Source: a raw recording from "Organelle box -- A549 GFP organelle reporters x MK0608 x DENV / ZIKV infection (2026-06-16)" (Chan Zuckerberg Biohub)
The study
Live A549 human lung adenocarcinoma cells, each well carrying one GFP organelle marker and one mCherry virus reporter, are imaged with or without dengue or Zika virus, and with the replication inhibitor MK-0608 or its solvent DMSO. The collection pairs organelle, virus-reporter and label-free images across these conditions.

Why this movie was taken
It is one of 16 fields of well C5 (Zika virus plus DMSO vehicle, no antiviral); fields may overlap. It was not chosen for what it shows. Top left: GFP-TOMM20 (mitochondrial outer membrane), a maximum projection that may not span the whole cell depth. Top right: label-free phase, one plane. Bottom left: mCherry pAL17, a ZIKV translocation sensor; from general knowledge, such sensors are anchored in the endoplasmic reticulum and enter the nucleus if cut by the viral protease. Bottom right: merge, GFP green, mCherry magenta. Four frames at 0, 6, 12 and 18 h after the first; filming began a few hours after virus addition, dose not given. 0.353 µm per pixel. Gamma 0.7, fixed contrast; bright parts may saturate. No bleaching, drift or focus correction. Cells may move, divide or detach between frames.

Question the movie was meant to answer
In cells given Zika virus without antiviral, do sensor location, mitochondria or cell appearance change over 18 h, and in which cells?

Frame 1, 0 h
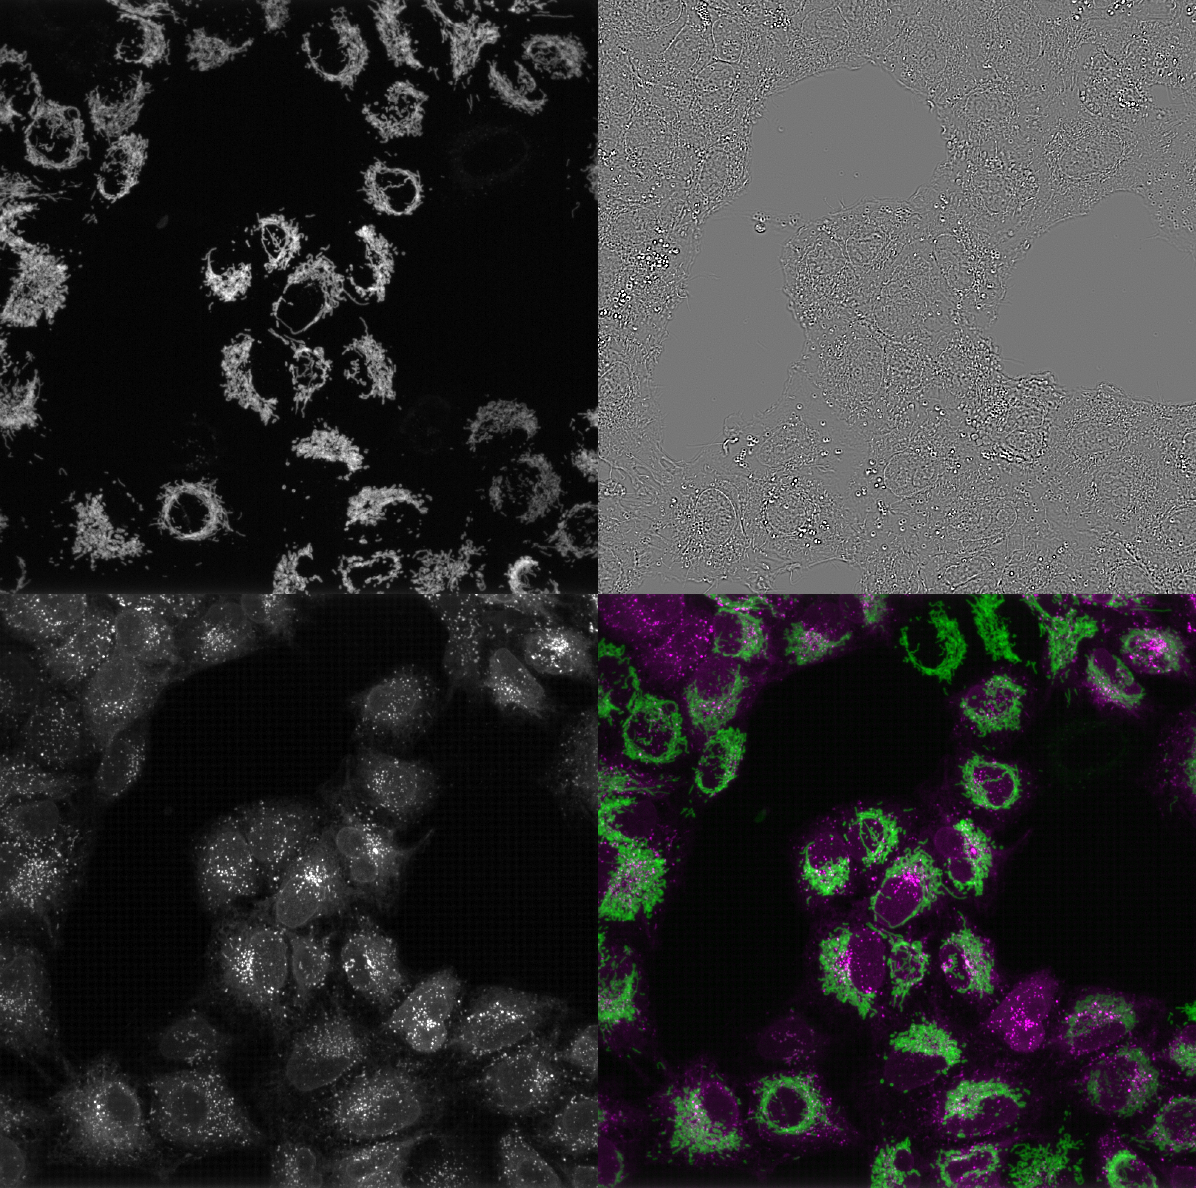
A549 lung epithelial cells form a flat, incomplete sheet here, joined to neighbours but bordering bare gaps into which they could spread. Zika virus is known to replicate on remodelled ER membranes, where its NS2B-NS3 protease cuts the viral polyprotein. The pAL17 sensor probably exploits that protease: intact, it should stay tethered at the ER; once cut, its mCherry part should enter the nucleus. TOMM20 marks the mitochondria, which supply ATP and carry MAVS, an adaptor for antiviral RNA sensing, and whose shape shifts with fission, fusion and stress. With only DMSO present, nothing blocks viral RNA synthesis.

At this early stage most cells look well spread, and none has an mCherry-filled nucleus. The sensor lies in diffuse cytoplasmic signal, in thin rims around several nuclei, as expected if it sits in the nuclear envelope, which is continuous with the ER, and in bright juxtanuclear puncta, possibly lysosomes, where mCherry resists degradation. Several nuclei, including one in the central cluster, carry a modest diffuse signal. Uninfected fields show the same rims, puncta and modest nuclear signal, so this is the uncut baseline and needs no early cleavage. Mitochondria crowd around nuclei as rings or one-sided crescents; longer tubules mix with short rods, and several cells toward the lower edge already hold mainly short, rounded pieces. A few sensor-bearing cells have almost no TOMM20 signal, reflecting uneven marker expression rather than missing mitochondria. Infection cannot yet be assigned to any cell.

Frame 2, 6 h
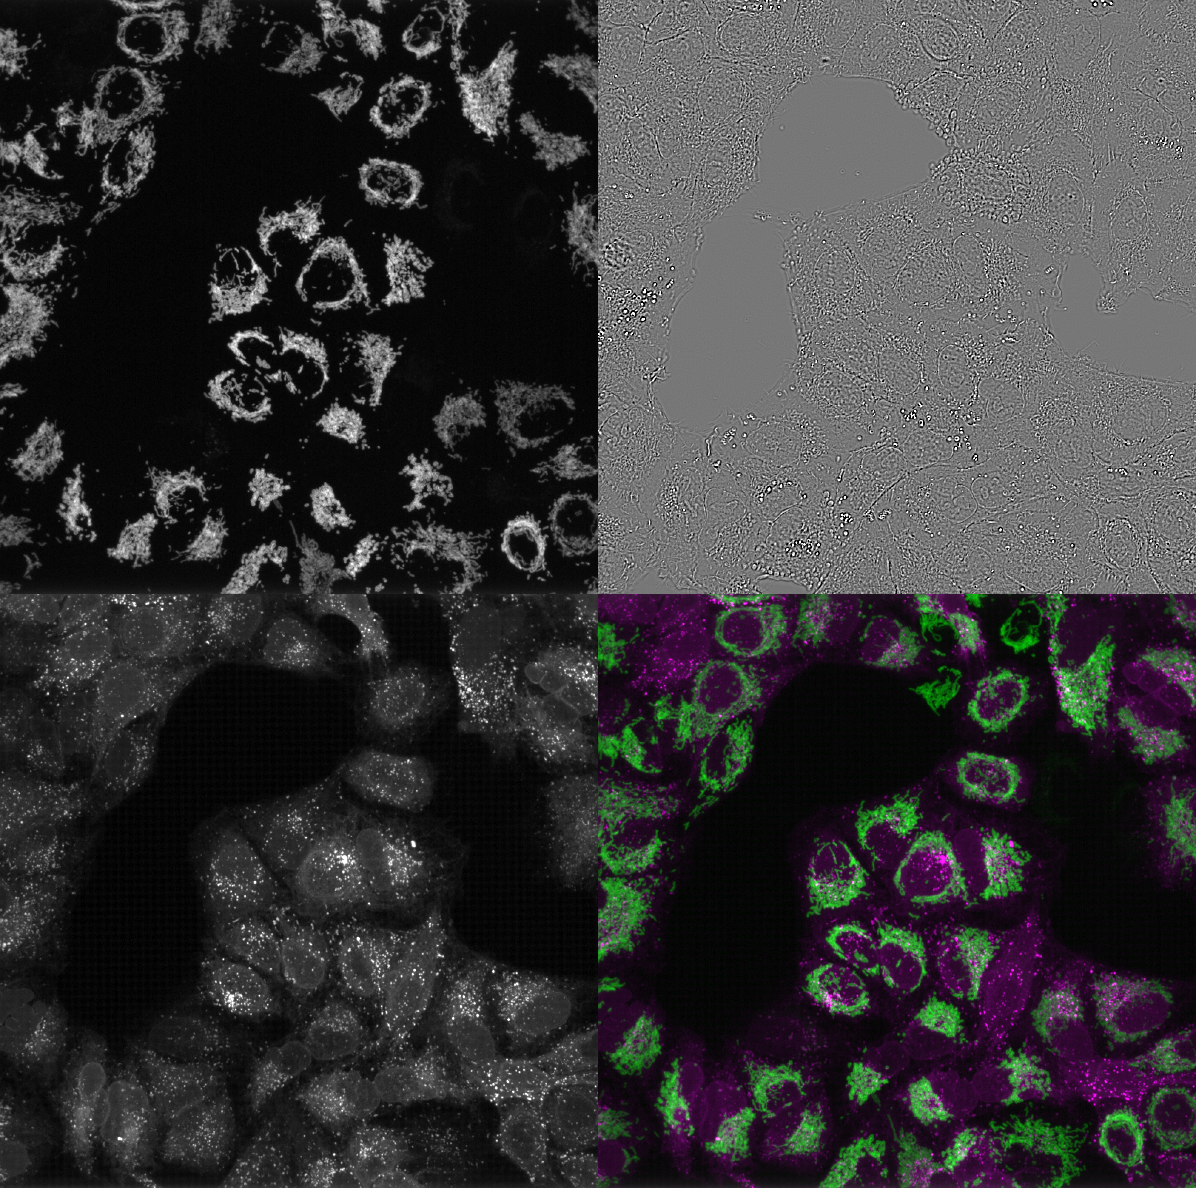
The epithelial sheet is spreading, with cells covering about two thirds of the visible right-hand gap while the left-hand gap shrinks by only about 15%. The sensor-bearing, TOMM20-poor cell beside the right-hand gap, compact and ruffled at 0 h, is probably the one now flattened and elongated there. Toward the lower edge, more and smaller mitochondrial clusters, some in pairs, suggest divisions or arriving cells, but six-hour spacing hides which. These are signs of viable, motile cells, not widespread Zika killing.

pAL17 still gives no clear evidence of protease cutting: puncta persist, rims still outline many nuclei, and nuclei remain only modestly diffuse, much as at baseline. The oval cell between the two gaps has a brighter body, but phase shows it compact and granular, so thickness could explain this. Toward the upper right, one nucleus is already divided into several lobes without being filled, so lobing here does not depend on sensor cutting.

The mitochondria have not clearly changed. Short, rounded pieces fill several lower cells, as they did at 0 h, while neighbours keep tubules, and across the field the mitochondria are as elongated as before. The short forms probably reflect existing differences between cells, including recent division, rather than a new response to the virus.

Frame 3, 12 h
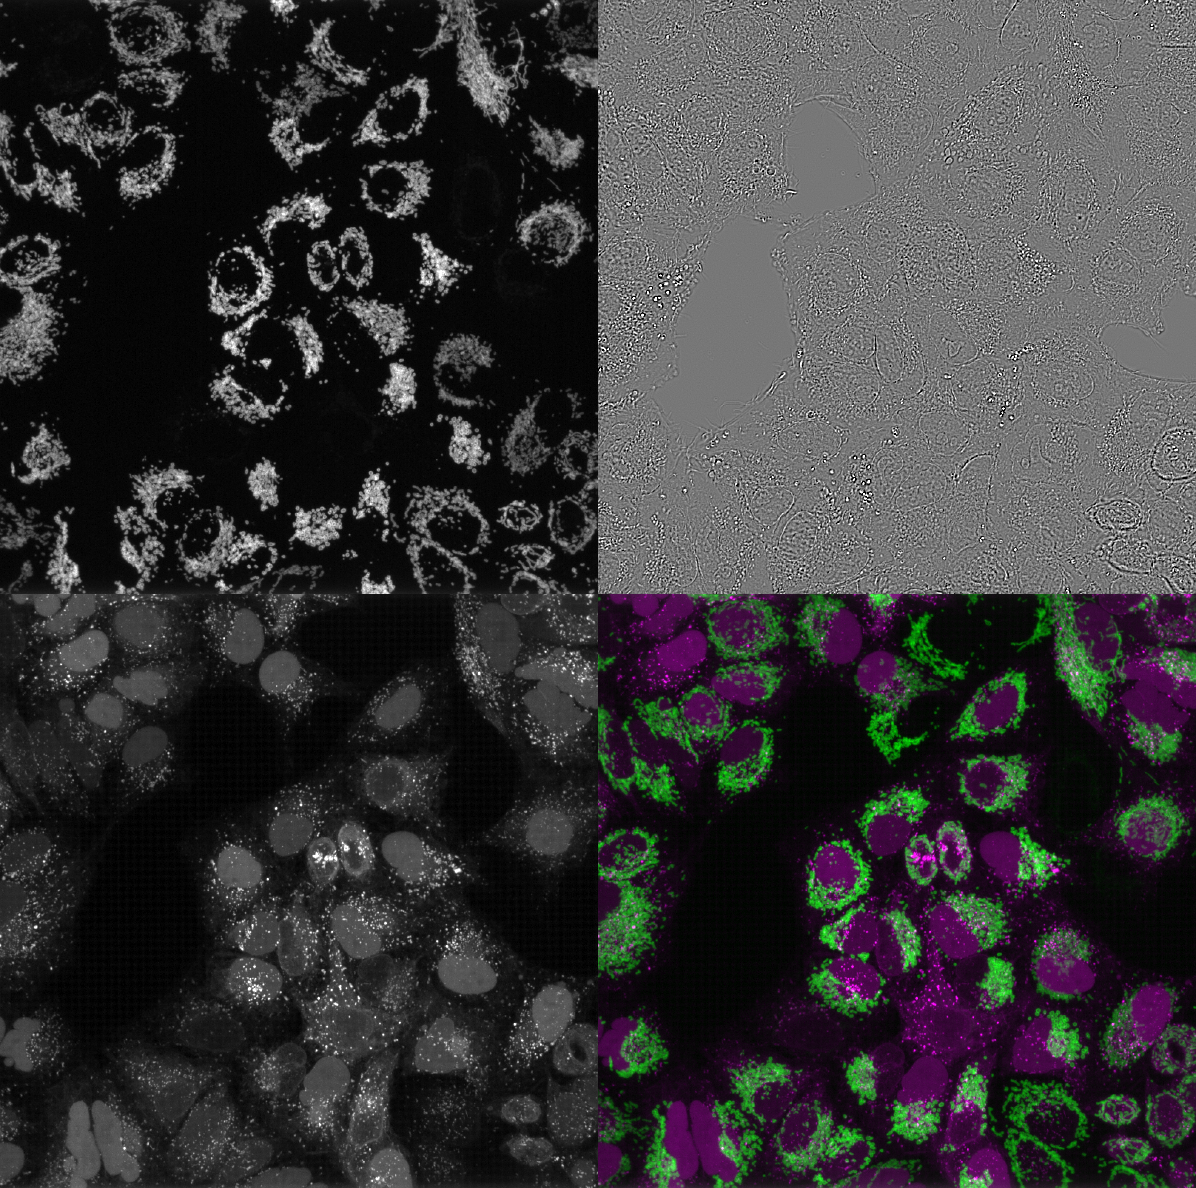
Viral protease now appears active in many cells: pAL17 has moved from cytoplasm to nucleus, with smooth, sharply bounded mCherry filling about twenty nuclei, in the central cluster, along the upper edge and toward the lower left and lower right, well above the earlier diffuse baseline. Because many of these cells are spread and in interphase, thickness or mitosis is an unlikely explanation, and uninfected fields at this time show essentially no such filling. The likely sequence is viral RNA translation, NS2B-NS3 accumulation, then sensor cutting at the ER. Some neighbours, including a puncta-rich, TOMM20-poor cell below the central cluster, still lack clear nuclear enrichment, so infection or its timing is probably uneven.

Mitochondria have shifted from tubules to short, rounded pieces over most of the sheet, some ring-like as if swollen. Cells with weakly marked nuclei near the lower right show this too, so fragmentation does not simply follow sensor cutting. Uninfected cells imaged in the same way keep more tubules at this time, which makes imaging stress alone less likely, but few fields are available and some short mitochondria occur there too; infection or a shared stress spreading between cells could contribute.

Paired small cells in the central cluster, and a rounded, refractile pair toward the lower right, are probably new daughters; neither pair has smoothly filled nuclei. The sheet keeps closing its gaps, so entry into the reporter-positive state precedes any widespread cell loss.

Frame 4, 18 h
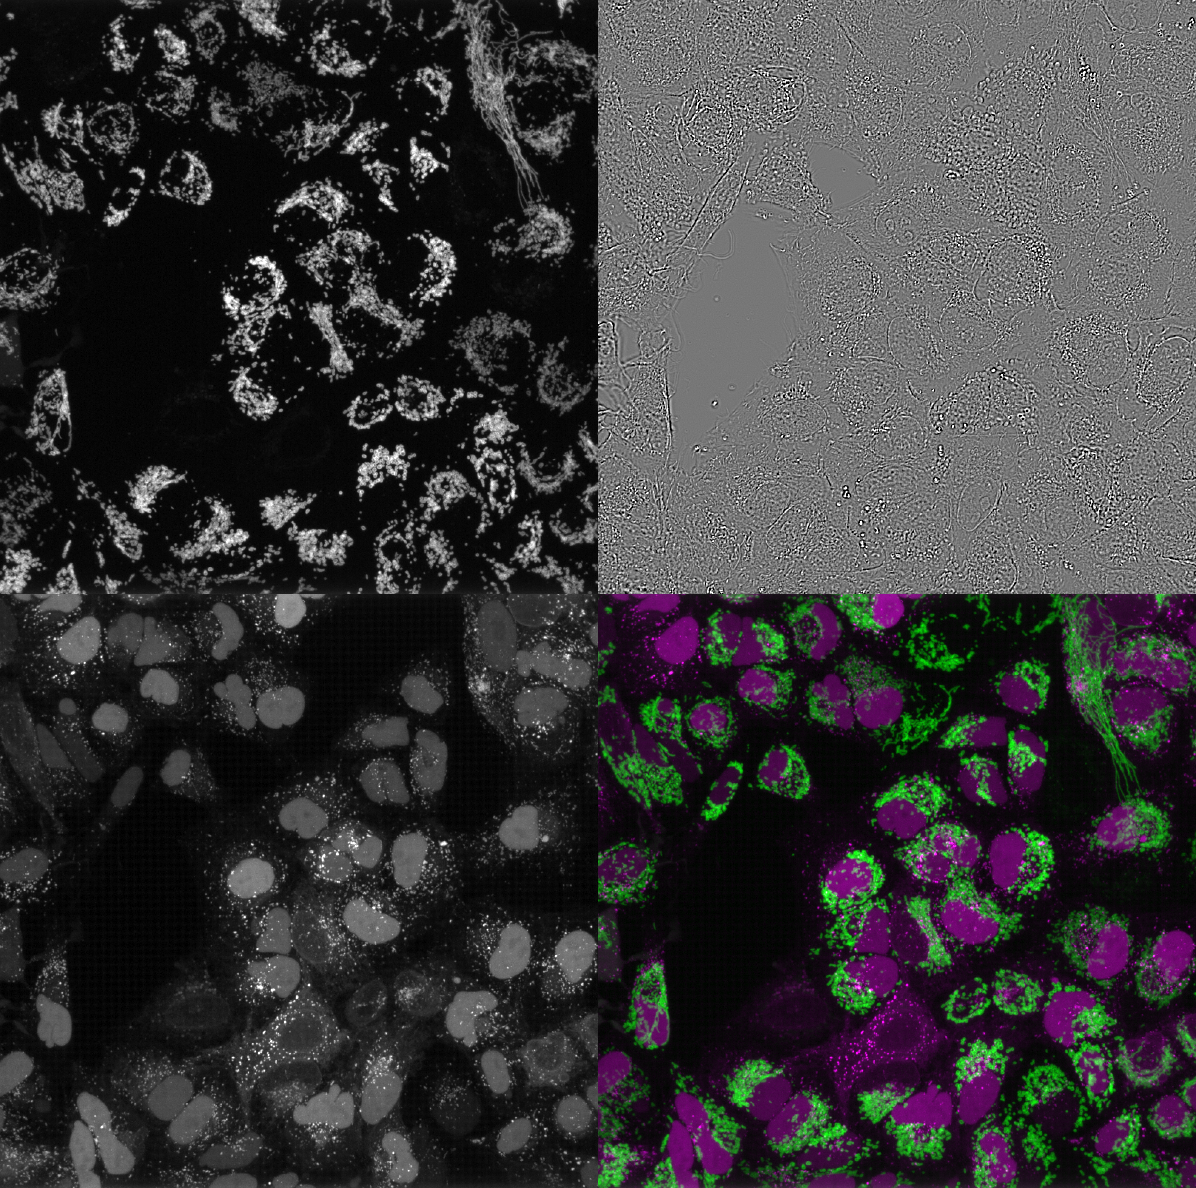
Protease cutting probably continues to accumulate and spread through the sheet: pAL17 fills roughly twice as many nuclei as at 12 h and fills many more strongly, notably in the central cluster, along the upper edge and toward the right, whereas nuclei in uninfected fields remain unfilled. Several marked nuclei are notched or lobed. Zika replication membranes gather on one side of the nucleus in infected A549 cells [PMC13288479] and could press on it, but uninfected A549 cells also have lobed nuclei, as did cells here before any filling, so filling may simply make existing lobes easier to see.

The response remains uneven. The puncta-rich, TOMM20-poor cell below the central cluster and its neighbour by the gap still lack nuclear enrichment, so they may be uninfected, at an earlier stage or poor reporters.

Mitochondria stay mostly short and ring-like, including in weakly marked cells. The upper-right cell is an exception, drawing long tubules into a stretched bundle although its nucleus is moderately filled, so sensor cutting does not require fragmentation.

A new small pair below the central cluster is probably two daughters. Cells have closed the right-hand gap and narrowed the upper one, but the left-hand gap barely shrinks. Along its left margin some cells have drawn in to narrow, taut-edged shapes trailing thin tethers, and one at the field edge shows diffuse TOMM20 signal; these may be retracting or failing cells. Cell bodies elsewhere look coarser and more granular in phase. Through 18 h the sheet shows infection-like reporter activity and early, local cell damage, without widespread death.

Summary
In these A549 cells, Zika NS2B-NS3 protease should cut the virus's polyprotein at the ER and also release pAL17's mCherry into the nucleus, so nuclear mCherry is an indirect sign of viral translation. At 0 and 6 h the cells kept the sensor in diffuse cytoplasmic signal, nuclear rims and puncta, with only the modest nuclear signal that uninfected cells also show. By 12 h about twenty nuclei had filled; by 18 h about twice as many had, and many were brighter, while some cells still lacked enrichment. This fits delayed, uneven infection, with protease building up before the sensor responds.

The mitochondrial network changed alongside. Mixed rods and tubules at 0 and 6 h, with short pieces already in several lower cells, gave way to widespread rounded or ring-like pieces at 12 and 18 h, including in cells with weak nuclear sensor. Meanwhile cells spread into the gaps, closing the right-hand one by 18 h, and paired small cells suggested divisions. At 18 h a few cells beside the left-hand gap looked drawn in and tethered, possibly early damage; widespread death was not seen.

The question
The movie answers partly. Sensor location clearly changes: comparing 0 and 6 h with 12 and 18 h shows nuclear filling across the central cluster, upper edge, lower left and lower right, but not in the puncta-rich, TOMM20-poor cell below the cluster or its gap-side neighbour. Virus is the likely cause: in two uninfected fields, one with DMSO and one with MK-0608, nuclei did not fill over 18 h. Two infected fields given MK-0608 had fewer filled nuclei at 12 h but many by 18 h, as if infection were delayed rather than blocked; these are few fields from single wells. Mitochondria also shorten, between 6 and 12 h, without strictly matching nuclear sensor. Average shortening is modest; uninfected cells change less and the infected MK-0608 fields fall between or close to them, so a viral cause is plausible but unproven. Cell appearance changes through spreading, crowding, coarser texture and, at the left margin, retraction by 18 h. An independent viral stain and replicate wells are needed. Six-hour spacing limits tracking and onset times.

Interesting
1. Two TOMM20-poor cells below the central cluster lack nuclear sensor at 18 h, while many TOMM20-bright neighbours have it. They could belong to a less susceptible subclone, but a TOMM20-bright cell just below them is also unfilled, so chance is as good an explanation. Confidence is low; stain for viral protein and compare TOMM20 levels over many fields.

2. The upper-right cell keeps long mitochondrial tubules, stretched into a bundle at 18 h, while its nucleus gains moderate sensor. It may be at an earlier stage of infection, or its stretched shape may favour long mitochondria. Confidence is moderate that tubules and sensor cutting coexist, low on why; film it at short intervals, then stain for NS3. Nuclear lobing is a weaker clue, because uninfected cells show it too.

3. Small, probably newly divided pairs at 12 and 18 h show little nuclear filling. Nuclear envelope breakdown may disperse cut sensor, or dividing cells may be uninfected or earlier in infection. Confidence is low to moderate; image every 10 minutes with a DNA marker, then stain the tracked daughters for NS3.

